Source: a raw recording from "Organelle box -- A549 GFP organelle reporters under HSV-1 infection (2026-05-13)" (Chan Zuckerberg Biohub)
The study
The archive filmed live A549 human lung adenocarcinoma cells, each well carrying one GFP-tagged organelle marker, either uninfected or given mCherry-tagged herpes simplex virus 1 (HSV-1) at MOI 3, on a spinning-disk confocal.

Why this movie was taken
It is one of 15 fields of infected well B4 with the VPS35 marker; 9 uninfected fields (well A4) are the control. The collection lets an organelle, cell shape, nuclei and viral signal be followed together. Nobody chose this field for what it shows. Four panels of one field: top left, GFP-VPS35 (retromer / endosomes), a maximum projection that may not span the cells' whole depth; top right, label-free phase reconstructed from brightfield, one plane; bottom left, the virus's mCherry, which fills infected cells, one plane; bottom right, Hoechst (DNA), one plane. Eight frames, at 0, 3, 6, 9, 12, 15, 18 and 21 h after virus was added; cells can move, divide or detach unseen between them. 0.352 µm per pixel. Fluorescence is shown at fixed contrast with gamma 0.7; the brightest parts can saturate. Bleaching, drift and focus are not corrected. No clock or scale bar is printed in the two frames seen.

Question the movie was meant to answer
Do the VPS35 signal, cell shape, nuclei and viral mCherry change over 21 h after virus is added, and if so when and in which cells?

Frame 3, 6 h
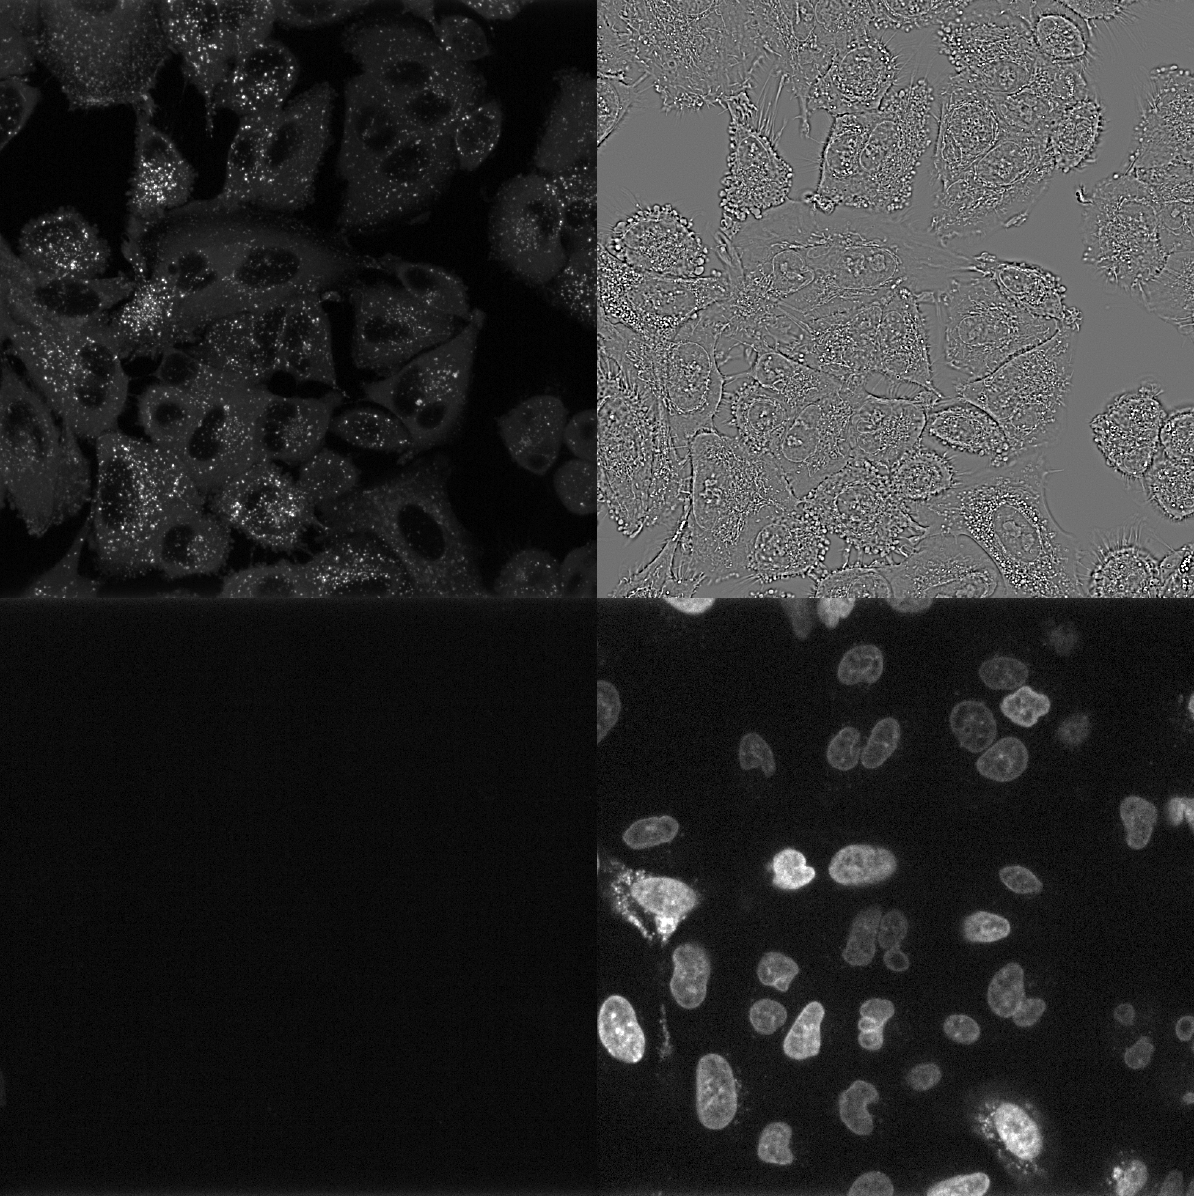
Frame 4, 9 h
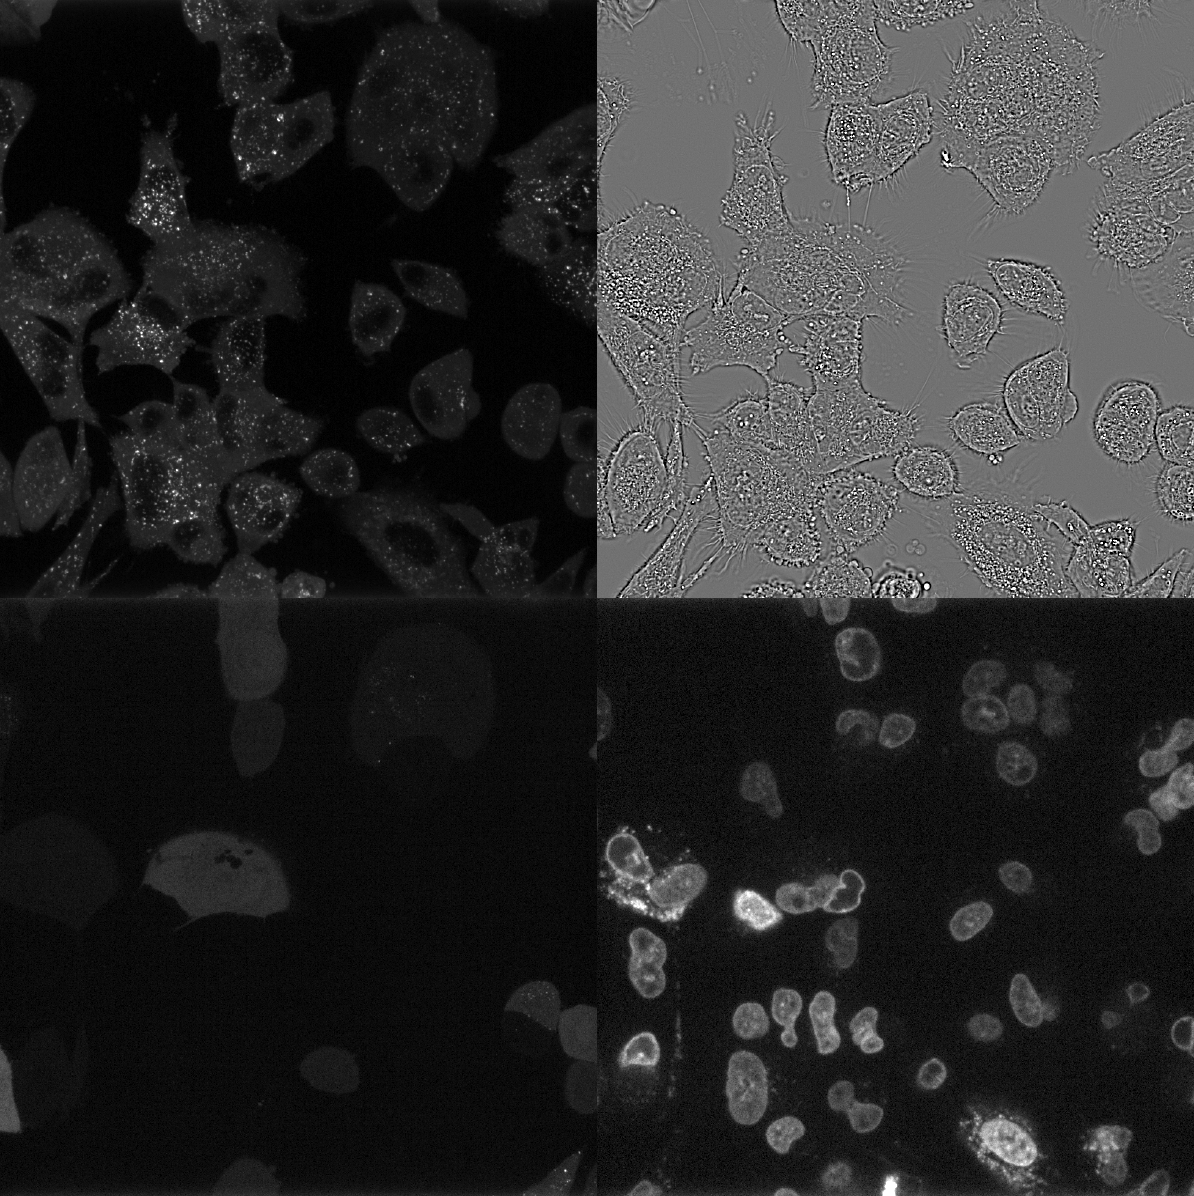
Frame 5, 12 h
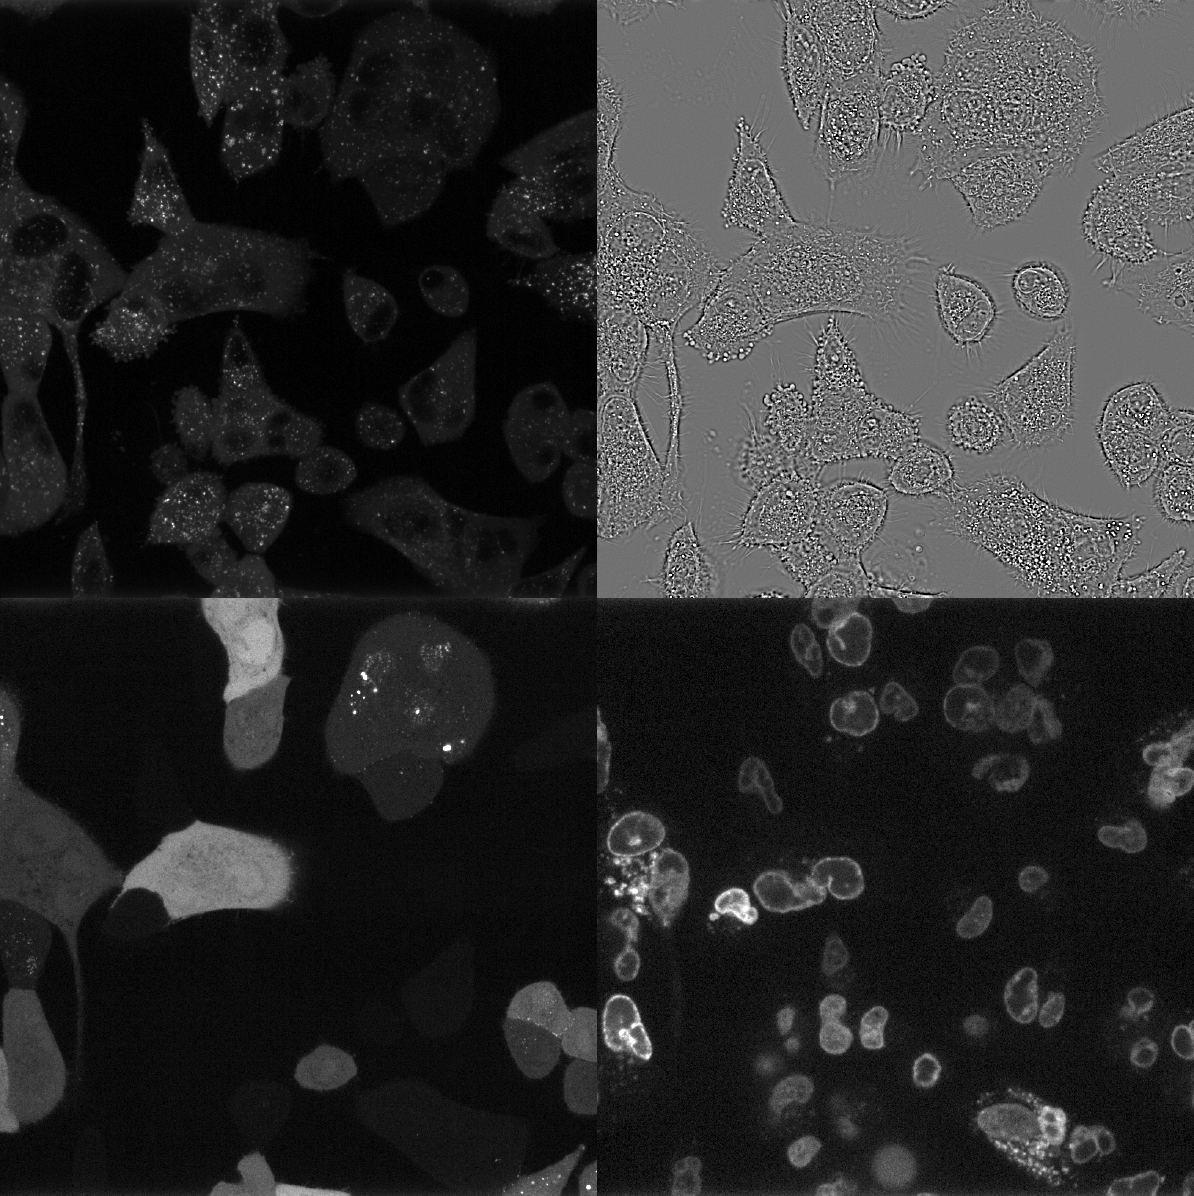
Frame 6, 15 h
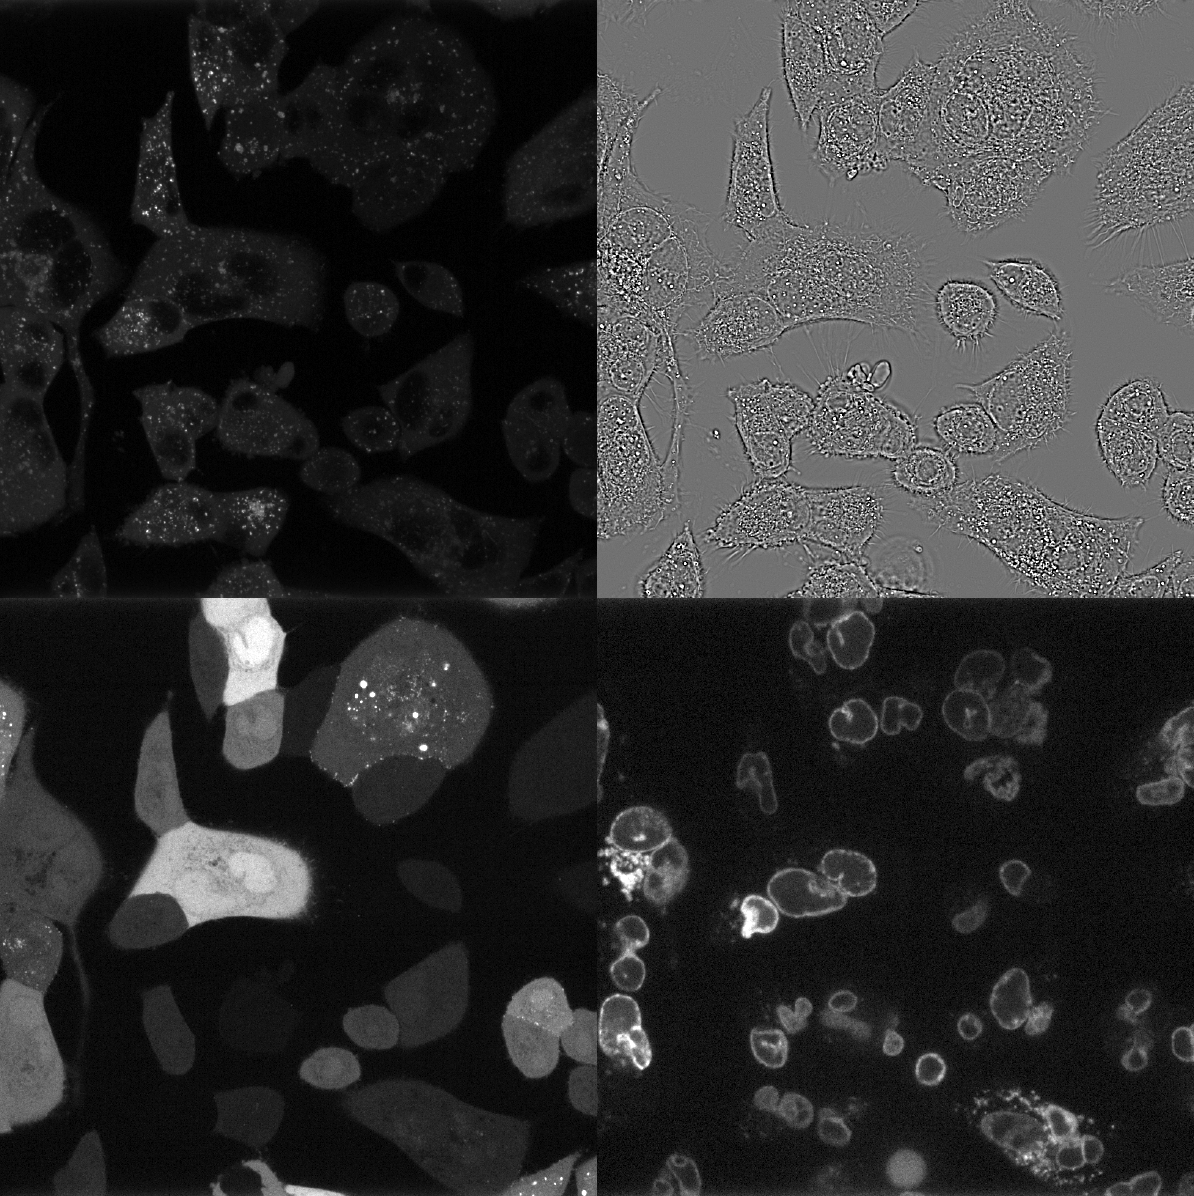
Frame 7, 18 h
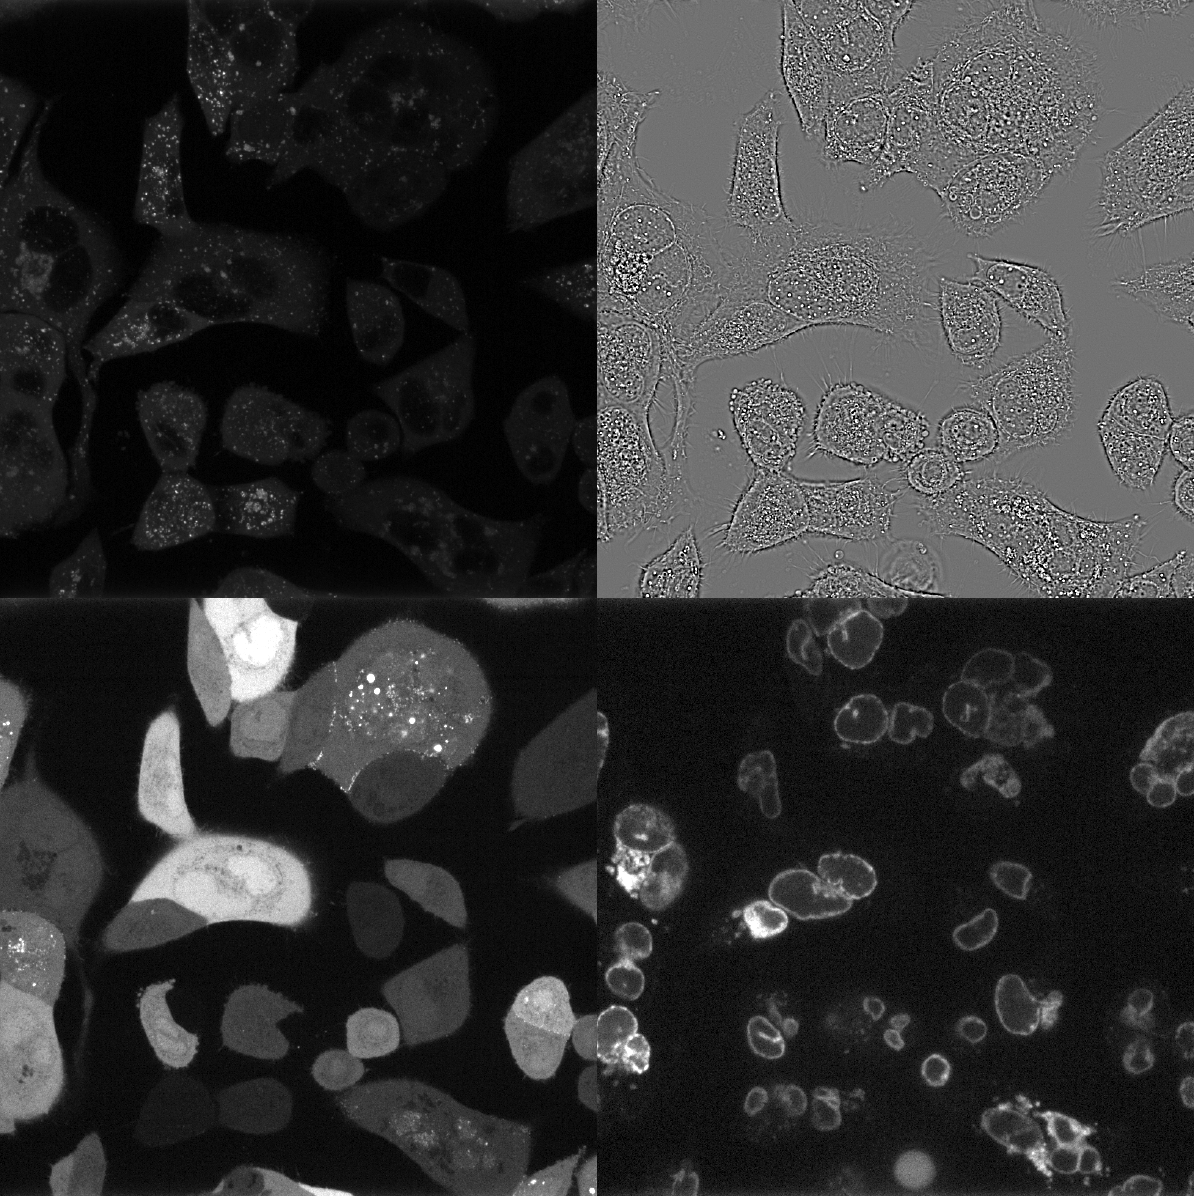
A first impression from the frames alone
Cells contract and lose contacts before the reporter appears, and some respread while infection advances. The frames show widespread contraction and retraction fibres at 6 h, when mCherry is essentially absent. Some contracted cells (the later bridging cell, a right-hand cell, the lower pair) are spread again at 15 to 18 h, and mCherry is rising in some of them. HSV-1 rounding is well known and is usually treated as one-way. Respreading during rising expression would suggest a transient early contractile or adhesion signal, for example an entry- or immediate-early-driven cytoskeletal response, separate from late cytopathic damage. That mechanism is inference. The low-mCherry cells may instead be abortively infected and recovering. Uninfected fields spread over the same hours, but they come from one other well.

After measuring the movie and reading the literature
A few herpes-infected cells shrink, then spread again
In herpes-infected lung cells the sheet pulls apart before most cells show the virus's red marker, and a few of the shrunken cells later flatten out again, although the sheet as a whole never recovers.

Between 3 and 6 h after virus was added, the A549 sheet in this field pulled apart. Cell cover fell from 0.87 to 0.77, then to 0.57 at 9 h. No mCherry was detected at 6 h, and a third of cell area was red at 9 h. The same fall occurred in 4 of 4 infected fields and in 0 of 2 uninfected ones, which kept spreading. In the other three infected fields a few cells (2-4% of cell area) were already red at 6 h. All infected fields come from one well.

Respreading is real but is a minority event: field cover never recovers. A binucleate cell on the right is spread at 6 h (about 920 µm²), contracts to 614 µm² with a bleb at 9 h, and reaches about 945 µm² at 15 h as its mCherry rises. Its left neighbour falls from about 880 to 324 µm² by 15 h and regains 488 µm² at 18 h, when its mCherry appears. A smaller cell above recovers too, but its turning point shifts with threshold. A fourth nearby cell hardly recovers. The lower pair and the bridging cell could only be judged by eye. Outlines come from a maximum projection, but single-plane phase shows the same reshaping.

Is regrowth tied to the reporter? Only weakly. Contraction, a minimum in the frame before onset, and regrowth were followed in 4 cells, three here and one in B_4_15. Over 11 onset tracks, 8 grew by at least 1.15-fold; after correcting for neighbours it is 7 of 10, against 2 of 9 tracks without a visible onset, which is not significant. Counterexamples exist: onset cells that did not grow, a red cell that dipped and recovered, and a B_4_7 cell that rounded and respread without visible mCherry. Two other never-red cells stayed small. Neither abortive recovery nor reporter-linked respreading explains every cell.

The first reader's mechanism, an entry- or immediate-early-driven contractile signal, is untested. It needs inhibitors, inactivated virus, an early-gene reporter and dense imaging, none available here. The mCherry promoter is unknown, so much viral gene expression may precede its signal. Mechanical reattachment after neighbours let go, or fusion in one island, remain possible.

Early rounding by HSV-1 is established knowledge. The nearest paper opened, PMC6249643, shows contraction and recovery for vaccinia and no volume oscillation for HSV. PMC5215335 shows that HSV-1 pUL7-pUL51 stabilises focal adhesions and delays rounding. What is left as new is a few HSV-1-infected A549 cells regaining spread area. That is a modest new case of a known kind.

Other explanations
Mechanical reattachment after neighbours let go (about 35% as the cause of respreading, compatible with the description): not separable at 3 h spacing.
Abortive infection and recovery (about 15% as the main cause): for it, 1 of 3 never-red tracks respread (B_4_7); against it, the other 2 shrank and stayed small (691 to 408, 532 to 414 µm², B_4_9) and the 4 followed respreaders all became red.
Fusion into larger outlines: plausible in the B_4_7 island, where several cells share one mCherry level by 12 h; not for the isolated cells.
Mitotic rounding: unlikely for the right-hand cell, which keeps two interphase-looking nuclei.
Projection, threshold or focus: GFP is a maximum projection at fixed threshold, so thin lamellae can drop out and absolute area is uncertain; dimming could mimic lasting shrinkage but not regrowth. Single-plane phase shows the same contraction and reshaping. Frames are not repeated and shifts are a few pixels. Identity across 3 h gaps is inferred from position and shape.
Handling or mock inoculation: not excluded with one control well.

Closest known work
Nearest opened: PMC6249643 (passages read). HSV-1-GFP in HeLa cells, MOI 10, cytopathic effect from 8-10 h; vaccinia cells shrink and recover in volume, with 'cell rounding early and cell flattening late' cited for vaccinia. Same: live contraction then recovery in a viral infection. Differs: recovery is vaccinia's, and HSV showed no volume oscillation (volume, not spread area). Left as new: a few HSV-1-infected A549 cells regaining spread area.
PMC5215335 (passages read): HSV-1 pUL7-pUL51 stabilises focal adhesions; deletion mutants are rounder at 8 h and 16 h. A candidate reason for respreading; fixed cells, no respreading in the passages read.
PMC5425256 (abstract only): vaccinia F11 drives RhoC-ROCK contraction from 2 h; contraction and blebbing are common in viral infections.
PMC10385634 (abstract only): HSV-1 ICP4-associated Rap1b activation from early infection.

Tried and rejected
Hole-filled cover failed when control gaps became enclosed; replaced by a check. Watershed at 6 h and for the lower pair at 9-15 h failed; values discarded. The right-hand cell's 1179 µm² at 15 h includes a touching neighbour; 946 used, lowering its ratio from 1.92 to about 1.54. B_4_7 track 4 (gains a neighbour) dropped from the corrected count; debris track B_4_7 number 0 excluded. At the lowest threshold neighbours merge. Already-red tracks mostly stayed constant: 1 of 6 grew by at least 1.15-fold first to last. A B_4_15 cell already red at 9 h dipped (392 to 282) and recovered (417), so a dip is not confined to the pre-onset frame. Six topical searches found no direct report of HSV-1 respreading; a limited search.

